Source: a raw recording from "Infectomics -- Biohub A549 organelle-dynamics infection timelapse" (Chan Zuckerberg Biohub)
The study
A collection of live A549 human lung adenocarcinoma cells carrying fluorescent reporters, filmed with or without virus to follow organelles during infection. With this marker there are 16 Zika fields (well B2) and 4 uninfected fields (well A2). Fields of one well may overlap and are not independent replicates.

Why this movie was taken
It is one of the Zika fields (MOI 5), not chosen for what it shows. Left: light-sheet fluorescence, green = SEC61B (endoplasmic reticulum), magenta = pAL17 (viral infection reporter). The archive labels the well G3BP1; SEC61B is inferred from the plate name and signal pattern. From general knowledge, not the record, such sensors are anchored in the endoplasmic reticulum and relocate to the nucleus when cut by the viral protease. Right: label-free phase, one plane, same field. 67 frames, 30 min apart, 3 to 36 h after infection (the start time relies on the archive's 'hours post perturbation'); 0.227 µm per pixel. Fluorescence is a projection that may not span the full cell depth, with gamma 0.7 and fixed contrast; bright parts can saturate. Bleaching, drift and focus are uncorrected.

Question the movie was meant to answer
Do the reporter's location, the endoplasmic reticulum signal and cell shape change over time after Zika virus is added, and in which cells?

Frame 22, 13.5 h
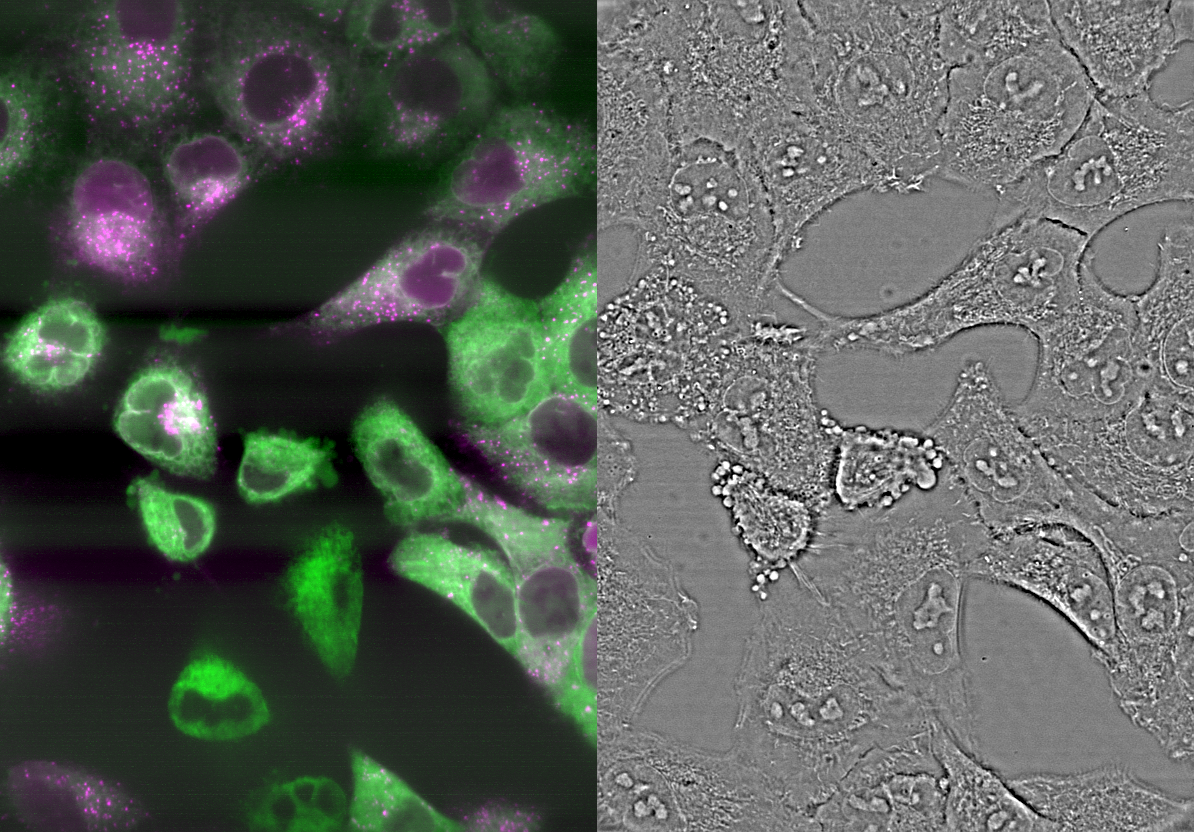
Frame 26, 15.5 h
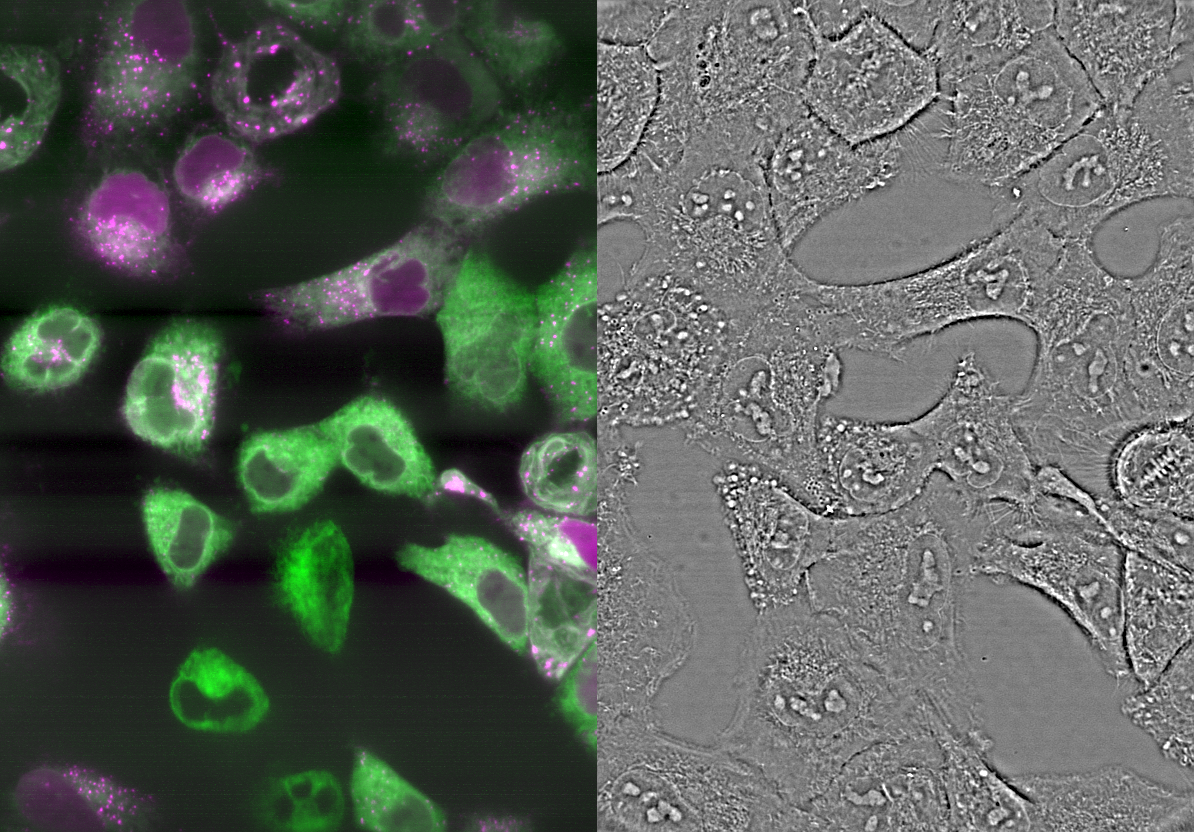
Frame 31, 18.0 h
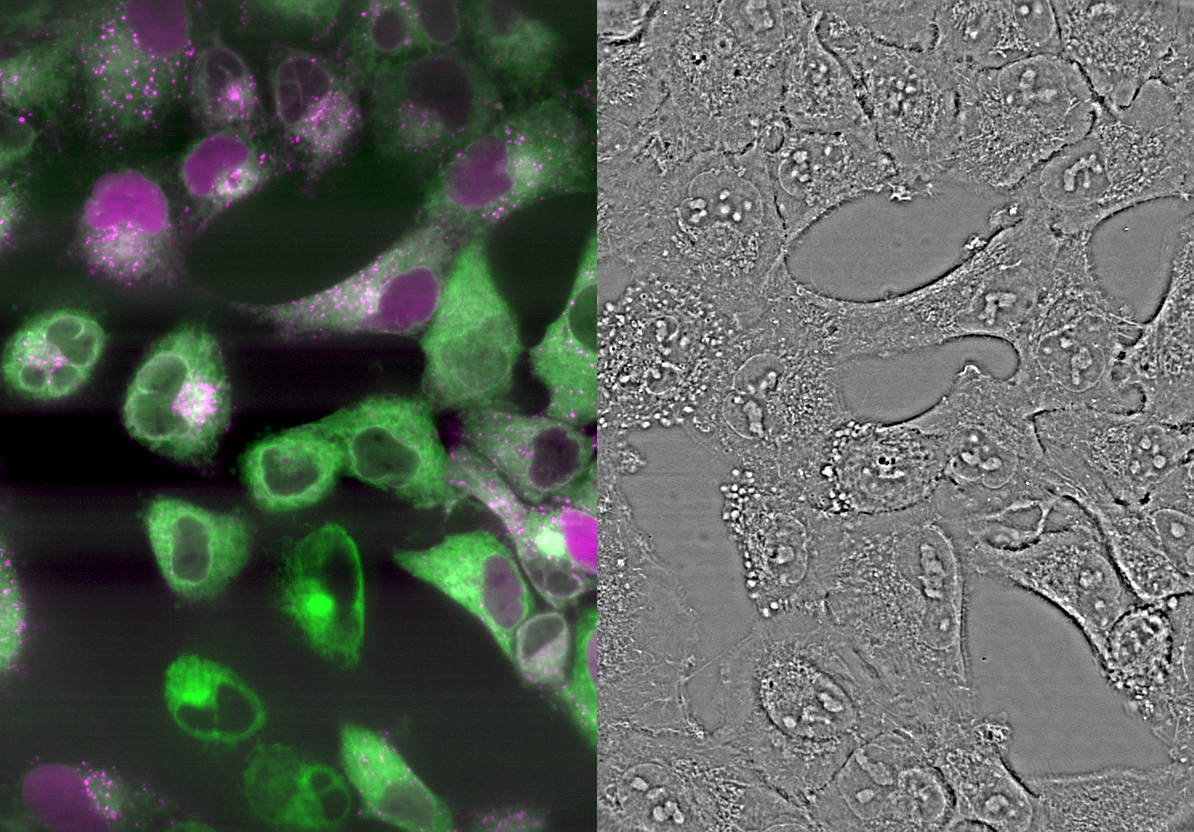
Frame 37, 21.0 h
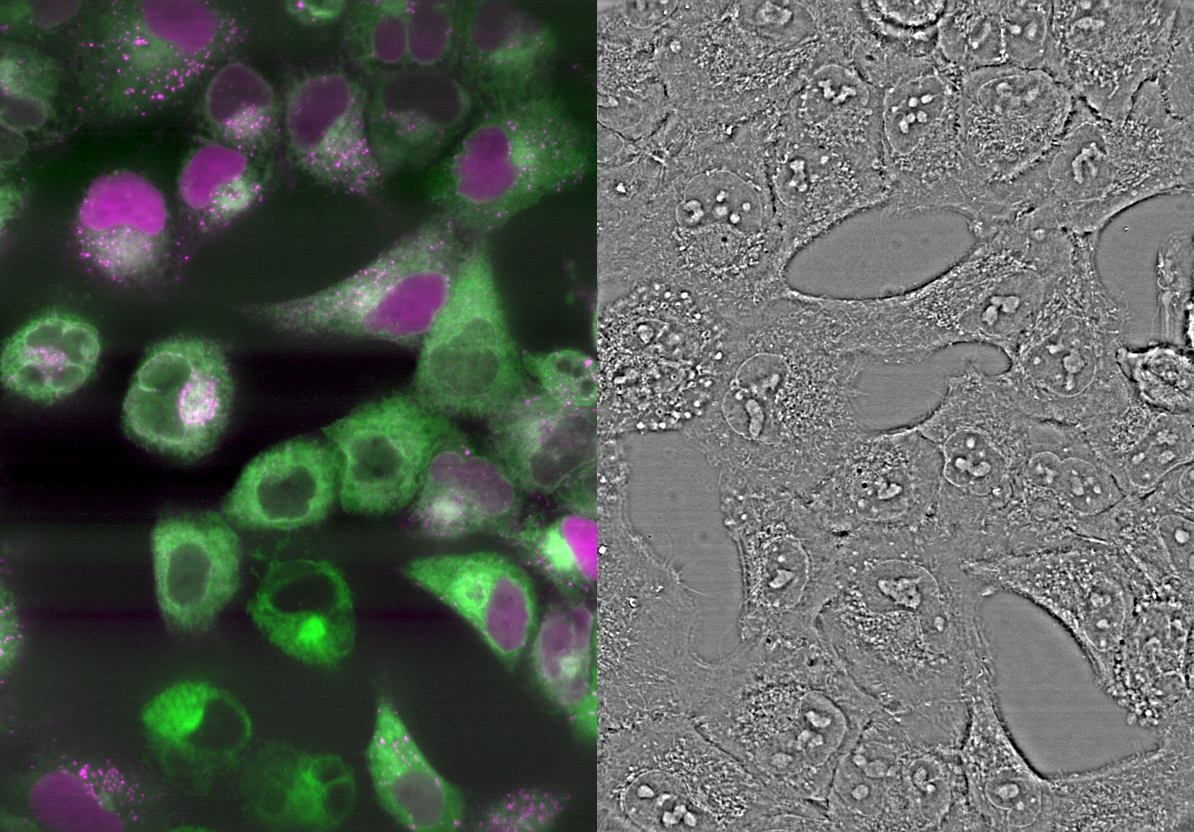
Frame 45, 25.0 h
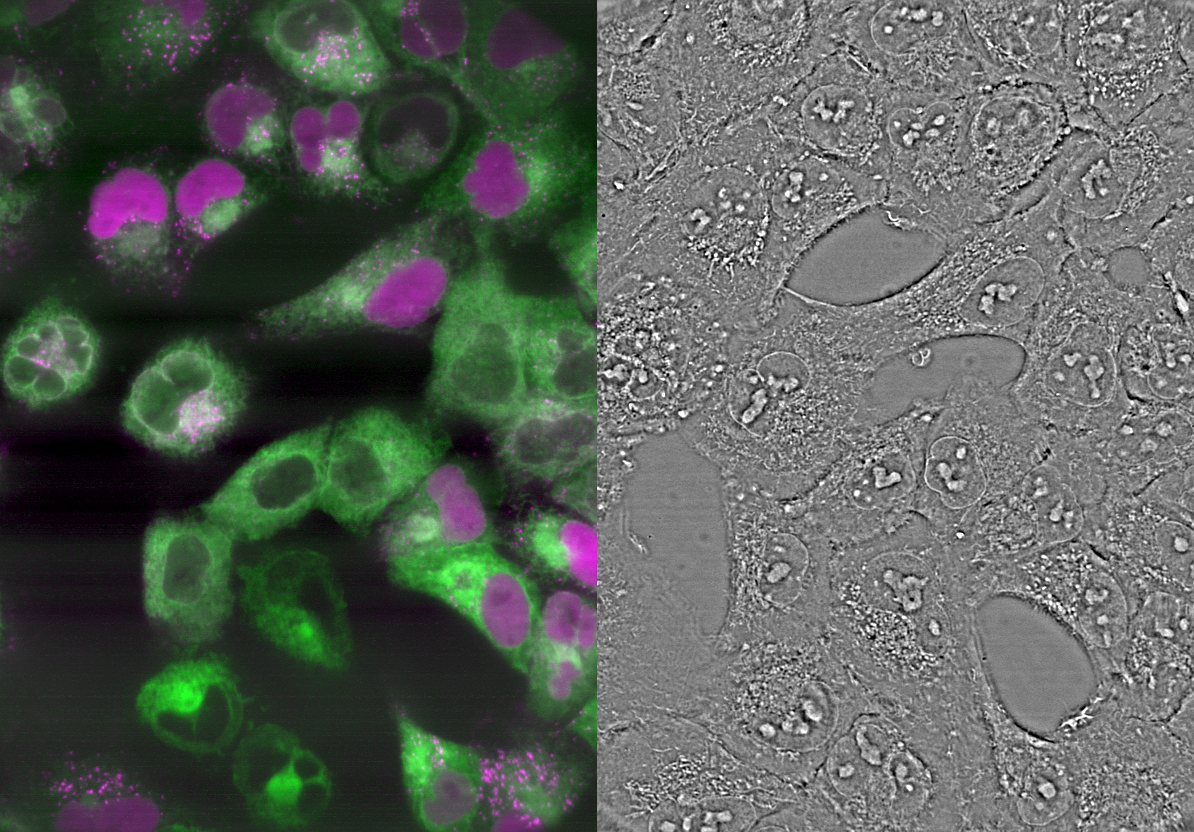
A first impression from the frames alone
Sister cells fill their nuclei with pAL17 together, while unrelated pairs differ by hours. Seen: the upper-left daughters (born about 6 h) switch from 14 h, the first sisters (born about 5 h) from about 18 h, and the upper punctate pair (born about 17 h) between 18 and 21 h. The delay from division to switch therefore runs from a few hours to about 13 h, yet within each pair the onsets are close. Inference: timing is set by something inherited, such as the viral load of an already infected mother, reporter dose or host state, and not by time since division. For the two early pairs this would mean that infection, or commitment to it, preceded division. Sisters also share position and reporter level, and only three pairs are clear.

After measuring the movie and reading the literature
Sister cells' infection signals: loosely, not tightly, matched
After Zika infection, five of eight followed pairs of daughter cells began filling their nuclei with the infection sensor within about two hours of each other, but three pairs were four or more hours apart, and no clear excess over chance remained once the cells' birth times were taken into account.

When a cell in a Zika-infected culture divides, do its two daughters show infection at the same moment? The key limits come first: nothing here marks virus before the protease acts, so infection of a mother before division is unseen; the birth-matched test is not significant; and distance- and reporter-matched controls were not run.

The first reader's three pairs are real. All six nuclei fill, while one pair of control sisters does not by 36 h, so division alone is an unlikely cause. After undoing the display gamma and correcting a brightness wobble shared across fields, fitted onsets are 12.75 and 12.25 h for the upper-left pair, 15.25 and 17.5 h for the first sisters, and 20.25 and 19.5 h for the late punctate pair. The upper-left sisters nevertheless reach half of their rise about 3 h apart, and the first sisters' step near 19 h coincides with steps in other nuclei.

With five further pairs, from this and three other fields of the same well, 5 of 8 pairs begin within 2.25 h and 3 of 8 are 4.0-4.5 h apart. The clearest discordant pair, in field 003003, begins at 19.75 and 24.25 h, a lag plain by eye. All eight were chosen because both daughters fill, so pairs with a single switching sister were not counted.

Sisters differ by a median of 2.1 h, other cells in the same field by 4.25 h, and random re-pairing gives p=0.010. But birth time goes with onset (rho 0.77), partly because a daughter cannot show a filled nucleus before it is born and the fit begins after birth. Shuffling only among early-born or late-born cells leaves 2.47 v 3.50 h (p=0.099; 0.20 by a second criterion). The three late-born pairs show no excess. The five early-born pairs show a weak trend (p=0.055; 0.16).

Place may matter: one cell touching pair T starts at nearly the same time. Twelve cells without a seen division start between 11 and 18 h, so a broad spread needs no inheritance. Projection may shift individual onsets, but is unlikely to create lasting filling.

So these eight pairs resemble each other modestly and time since division is not a fixed clock (2.5-12.5 h in 16 daughters). Whether anything is inherited cannot be told. The nearest opened paper, PMC5850402, times first nuclear signal in single Zika-infected A549 cells; only the sister comparison would be new. Deciding it needs all sixteen fields, every division scored, and matched neighbours.

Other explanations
1. A specific inherited determinant (viral load, replication sites or host state from an infected mother), about 25-30%. For: unrestricted p=0.010; five early pairs 2.05 v 3.82 h, p=0.055. Against: same early pairs p=0.16 by the 1.5x criterion; stratified p=0.099-0.20; 3 of 8 pairs 4.0-4.5 h apart; L's half-rises 3.2 h apart.
2. Shared place: in 003003 one neighbour touching pair T starts at 11.75 h against 12.25 and 13.75 h. One example; no distance-matched test. May add to any explanation.
3. Reporter dose. Baseline nuclear red v onset rho 0.03, p=0.87 (0.18, p=0.36 by 1.5x). The earlier sister had the higher baseline in some pairs only. Nuclear baseline is a weak proxy, so dose is not excluded.
4. Instrument: brightness wobble, -3% to +7%, lines up steps in unrelated nuclei. It sharpens apparent synchrony in S but does not make the filling.
5. Division alone triggers filling: against it, one control pair and the 12 cells that fill without a seen division.

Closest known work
Nearest: PMC5850402 (opened, keyword passages): A549 cells with a ZIKV-cleaved NLS-GFP reporter at MOI 10; first time of nuclear GFP in individual cells, and later death. Same cell line, virus and reporter type. The passages retrieved hold no sister comparison; mitosis is named as a future use. What would be left as new is only the sister comparison of onset times.
PMC9640912 (opened, keyword passages): FlavER in U2OS with dengue; nuclear translocation from about 8 h, per-cell half-maximum times (n=23). Same kind of measure; no daughter analysis in the passages.
PMC5671993 (opened, keyword passages): HSV-1 expression onset varies by more than 3 h between cells; discusses cell cycle and prior cell state. Different virus; no sister analysis in the passages.
PMC6418128 (abstract only): correlated, often synchronous transcription in uninfected sister cells.
PMC6303304 (abstract only): sister-cell correlations in division and death timing under drug.

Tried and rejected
Half-rise crossing: sensitive to dips and to the chosen plateau (T reads 5.4 h apart through a dip). Fixed 1.5x baseline: fails for H2, whose track is faulty at 16-18 h; that fault may also bias H2's fitted onset. Two tracks dropped from the timing test (u3, no clean nucleus before onset; v7, shallow rise). A pair dividing near frame 37 in 003003 was excluded because the mother's nucleus was already filled. The automatic bright-nucleus count gives false positives early (5-10 per field, control included), so only its trend was used. One mother's second daughter left the main field, and the daughter that stayed did not fill by frame 60; it could not be scored as a pair.
Projection and display: flattening depth mixes cytoplasm over or under the nucleus and can shift an onset by an unknown amount as nuclei move or change shape; the raw stack was not available. It is unlikely to create filling that persists for hours and is absent in the control pair. Saturation is small in these frames. Late drops in L1 and R2 are track drift, after onset.

